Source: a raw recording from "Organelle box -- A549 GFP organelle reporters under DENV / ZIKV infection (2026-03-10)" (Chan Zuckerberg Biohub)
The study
Live A549 human lung adenocarcinoma cells, each well carrying one GFP-tagged organelle marker, were imaged in 3D every 6 hours on a spinning-disk confocal, in two uninfected wells and in wells given Dengue or Zika virus. The archive gives no dose and says only that filming began a few hours after virus was added to the infected wells.

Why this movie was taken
It is one field from an uninfected control well, for comparison with infected fields carrying the same marker. Left: GFP-tagged ACTB, a marker for the actin cytoskeleton, as a maximum projection that may not span the whole cell depth, shown with gamma 0.7; the brightest parts can saturate. Right: label-free phase, one plane, reconstructed from brightfield. There are only four frames, at 0, 6, 12 and 18 h after the first; 0.353 µm per pixel. Cells can move, divide or detach unseen between frames. Contrast is fixed across movies with this marker; bleaching, drift and focus are uncorrected. No channel marks infection. Fields of one well may overlap. The field was not chosen for what it shows and may be uneventful.

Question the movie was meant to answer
Without virus, what do the GFP-ACTB signal, cell shape and cell arrangement look like over 18 h, and do they change?

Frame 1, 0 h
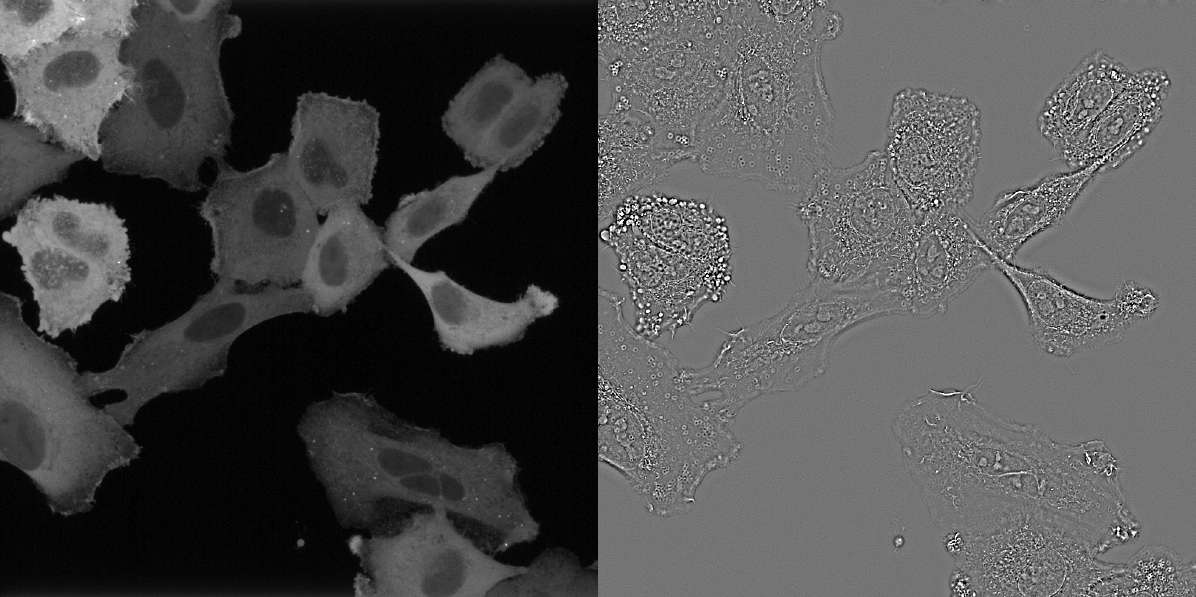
These A549 lung epithelial cells use β-actin both as soluble monomer and as filaments. Arp2/3-driven branched networks push out lamellipodia and ruffles, while bundled filaments with myosin II pull on adhesions and retract the rear. GFP-ACTB reports both pools, so a diffuse signal probably includes much monomer. The same reporter lights thick fibres in very bright uninfected cells elsewhere in this well, so it can enter stress fibres; thin or dim bundles could still be missed here. The experiment asks how stable this system is over 18 h without virus, as a baseline for infected wells.

The cells are attached, spread and subconfluent, in small contacting groups with open substrate between them. GFP-ACTB fills the cytoplasm, is lower in nuclei, and concentrates in ragged edge ruffles and short spikes, with no prominent stress fibres. Brightness differs severalfold between neighbours, probably from expression level and cell thickness. One central cell looks polarized, with a thin tail still touching its neighbours and a ruffled opposite end, suggesting migration. The upper-right island and the bright, knobbly-edged body at the left each hold paired nuclei, and in phase a dark line runs between them, favouring two abutting cells, perhaps sisters, over one binucleate cell. A spread lower cell holds several nuclear profiles with no such border. Uninfected cells therefore already vary widely in shape and nuclear arrangement.

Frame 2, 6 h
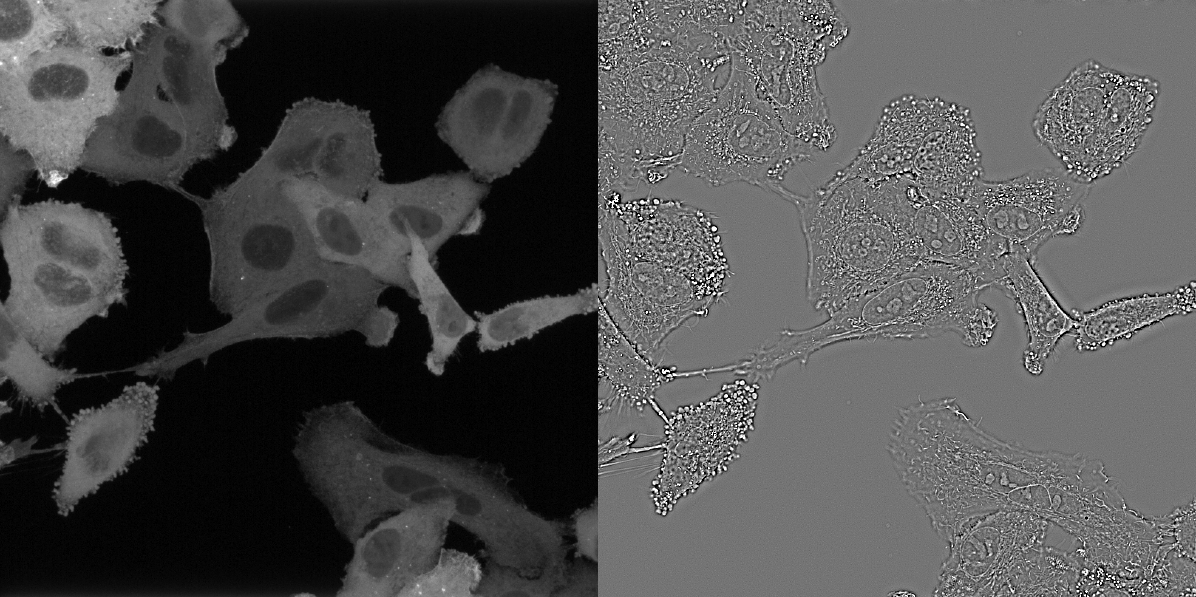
The cells have rearranged substantially while staying attached, so uninfected A549 cells clearly remodel between 6 h samples. The elongated cell below the central group has drawn its broad left end into a thin tether and now has a ruffled lobe at the opposite end, as expected if myosin II retracts a rear while branched actin drives a new front. Its dim neighbour has exchanged a ragged margin for a smooth, concave, GFP-ACTB-rimmed edge spanning two corners, probably an actomyosin arc under tension, and the gap between these two cells has closed.

Three single-nucleus cells (lower left, upper left and the polarized one) now have two smaller cells in their places, and the top cell of the central group shows two nuclear profiles where one lobed nucleus lay. Division is likely, especially for the polarized cell, where two narrow cells of nearly its own GFP-ACTB brightness touch tip to tip, and at lower left, where a compact, knobbly cell is tied to its neighbours by strands. Mitosis was not caught, and migration could contribute. The two nuclear pairs stay side by side, which sister cells or binucleate cells would both do. The left pair has spread by about 14% and dimmed by about 16% with little change in total signal, as expected from thinning.

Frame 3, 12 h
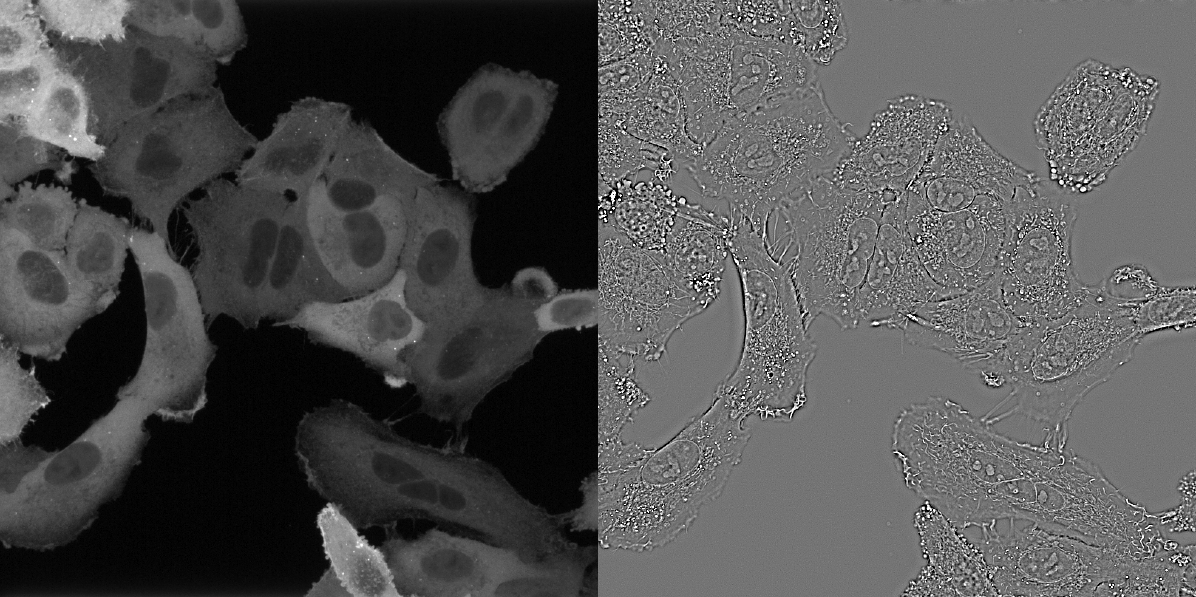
The cells have spread and tightened their contacts: cell cover rises from about 47% to 58% of the field, and the central cells are packed into a more continuous sheet that now touches the upper-left group. At lower left, the compact, knobbly cell has been replaced by two smooth, elongated cells joined end to end. It probably respread, taking up surface folds, but which cell it became is unclear at 6 h sampling. The upper of the two has a taut, concave flank and a GFP-ACTB-rich ruffle at its lower end, suggesting actomyosin tension on one side and branched-actin protrusion at the other. Fine spikes bridge the gap beside the dim central group, and the long tether is gone, either retracted or broken.

That dim group now has two parallel nuclei with a phase-visible border between them, so they belong to two cells; division is likely, though a neighbour moving in is possible. Three bordered cells now lie where the left pair was, which argues against a binucleate cell there. The upper-right island keeps its pair, of uncertain kind, and the large lower cell its several nuclei, the better case for multinucleation. The bright upper-left cell has given way to smaller, compact cells with roughly a third more signal, probably from rounding up in thickness after division or arrival from outside.

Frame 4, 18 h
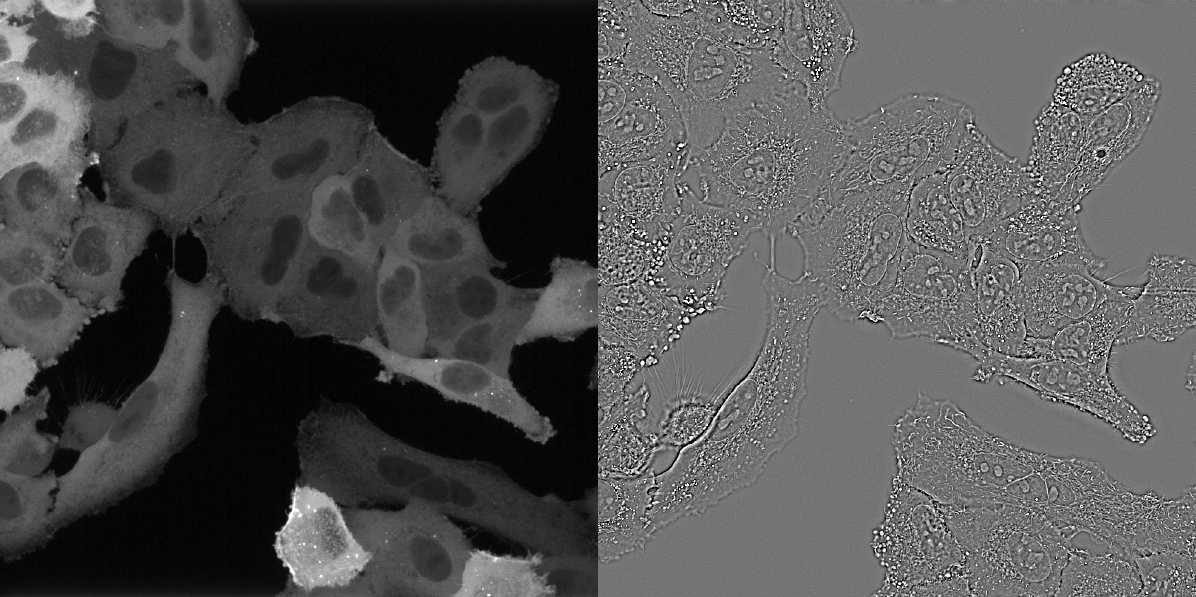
The uninfected cells have kept spreading and linking up, with cell cover now about 62% of the field. The upper-right island has elongated to touch the central sheet and shows three nuclear profiles instead of two; a phase border sets off a knobbly, one-nucleus cell at its far end, so it is a cluster of at least two cells and division may have added a nucleus. The large lower cell keeps its several nuclei in every frame, the firmest case for multinucleation. In the central sheet, the smooth-outlined bright cell has been replaced by two smaller cells of similar brightness, each with its own nucleus, so it probably divided. The parallel nuclei in the dim group have moved apart, as expected for two cells.

At lower left, one long, curved cell dominates where two met end to end; a second nucleus lies behind a gapped seam at the field edge, so its partner has probably shifted outward. The long cell shows no terminal ruffle and joins the central sheet by a contact and a taut strand, consistent with actomyosin tension on adhesions. Beside it, a small rounded cell trails fine fibres, probably retraction fibres. An adjacent cell has the same brightness, so the two may be new daughters, but partial detachment is possible.

Over 18 h GFP-ACTB stays mostly diffuse with transient edge ruffles, while shape and contacts change greatly without widespread cell loss. Infected wells must be judged against this variability.

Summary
A549 cells hold actin as monomer and filaments. Branched networks push edges forward, while actomyosin pulls on adhesions and contacts. GFP-ACTB reports both pools, so its mostly diffuse signal probably includes much monomer. At 0 h the cells form small, loosely linked groups with ragged, ruffled edges and open substrate between them. By 6 h they have changed shape strongly: one draws out a long tether behind a ruffled lobe, its neighbour gains a smooth, concave edge, and several single cells are replaced by two smaller ones, probably by division. By 12 h the central cells are packed into a flatter, more continuous sheet that touches the upper-left group, and smooth, elongated cells occupy the lower left. By 18 h this contact is broader and the sheet also meets the upper-right island. The central group and the cells joined to it hold about 6, 8, 9 and 11 nuclei in successive frames. Division probably explains much of this, but no mitosis was caught and cells also enter the field. Protrusion, contraction, contact formation and probably proliferation thus continually rebuild the population without widespread cell loss.

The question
The movie answers this partly. In all four frames GFP-ACTB is diffuse in the cytoplasm, lower in nuclei and enriched in edge ruffles and spikes, without prominent stress fibres. Median cell signal stays within about 10% of its starting value, so the general pattern is stable. Another uninfected field of this well does show thick GFP-ACTB stress fibres in its brightest cells, so their absence here is not a rule for controls. Brightness varies severalfold between cells; very bright compact cells occur at upper left and near the bottom at 12 and 18 h. Shape and arrangement change clearly: separated, ragged cells covering about 47% of the field (0 and 6 h) become a broader, flatter sheet covering 58% and then 62%. Cover also rises in two other uninfected fields, one from each well. Six-hour sampling leaves migration speed, many cell identities and most divisions unresolved, and a few fields cannot define the normal range. Rounding, tethers, bright cells and multiple nuclei all occur here without virus.

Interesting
1. The large lower cell keeps about three closely grouped nuclear profiles from 0 to 18 h while remaining spread. Failed cytokinesis, fusion or one lobed nucleus could explain this. I am fairly confident the profiles persist, but not of their origin. A membrane marker, DNA stain and z-stacks, then lineage imaging every few minutes, would test it.

2. A brighter cell in the central sheet at 12 h has a smooth, rounded boundary, with a dimmer neighbour's nucleus set into its edge. At 18 h two smaller cells of similar brightness, each with its own nucleus, take its place, so division and ordinary overlap are likeliest. Cell-in-cell invasion is a weak guess; in other human epithelial cells, entosis can follow mitosis and needs ROCK [PMC5505699]. Full-depth membrane imaging, a DNA marker and ROCK inhibition could separate these.

3. A knobbly, compact cell at lower left (6 h) is followed by smooth, spread ones (12 h). In other cells, bleb-like protrusions store excess surface on rounding, and fully spread cells are nearly smooth [PMC4807848]; the same may happen here, perhaps after division. I am moderately sure of the change, but not that it is the same cell. Fast imaging with membrane and cell-cycle reporters would test this.

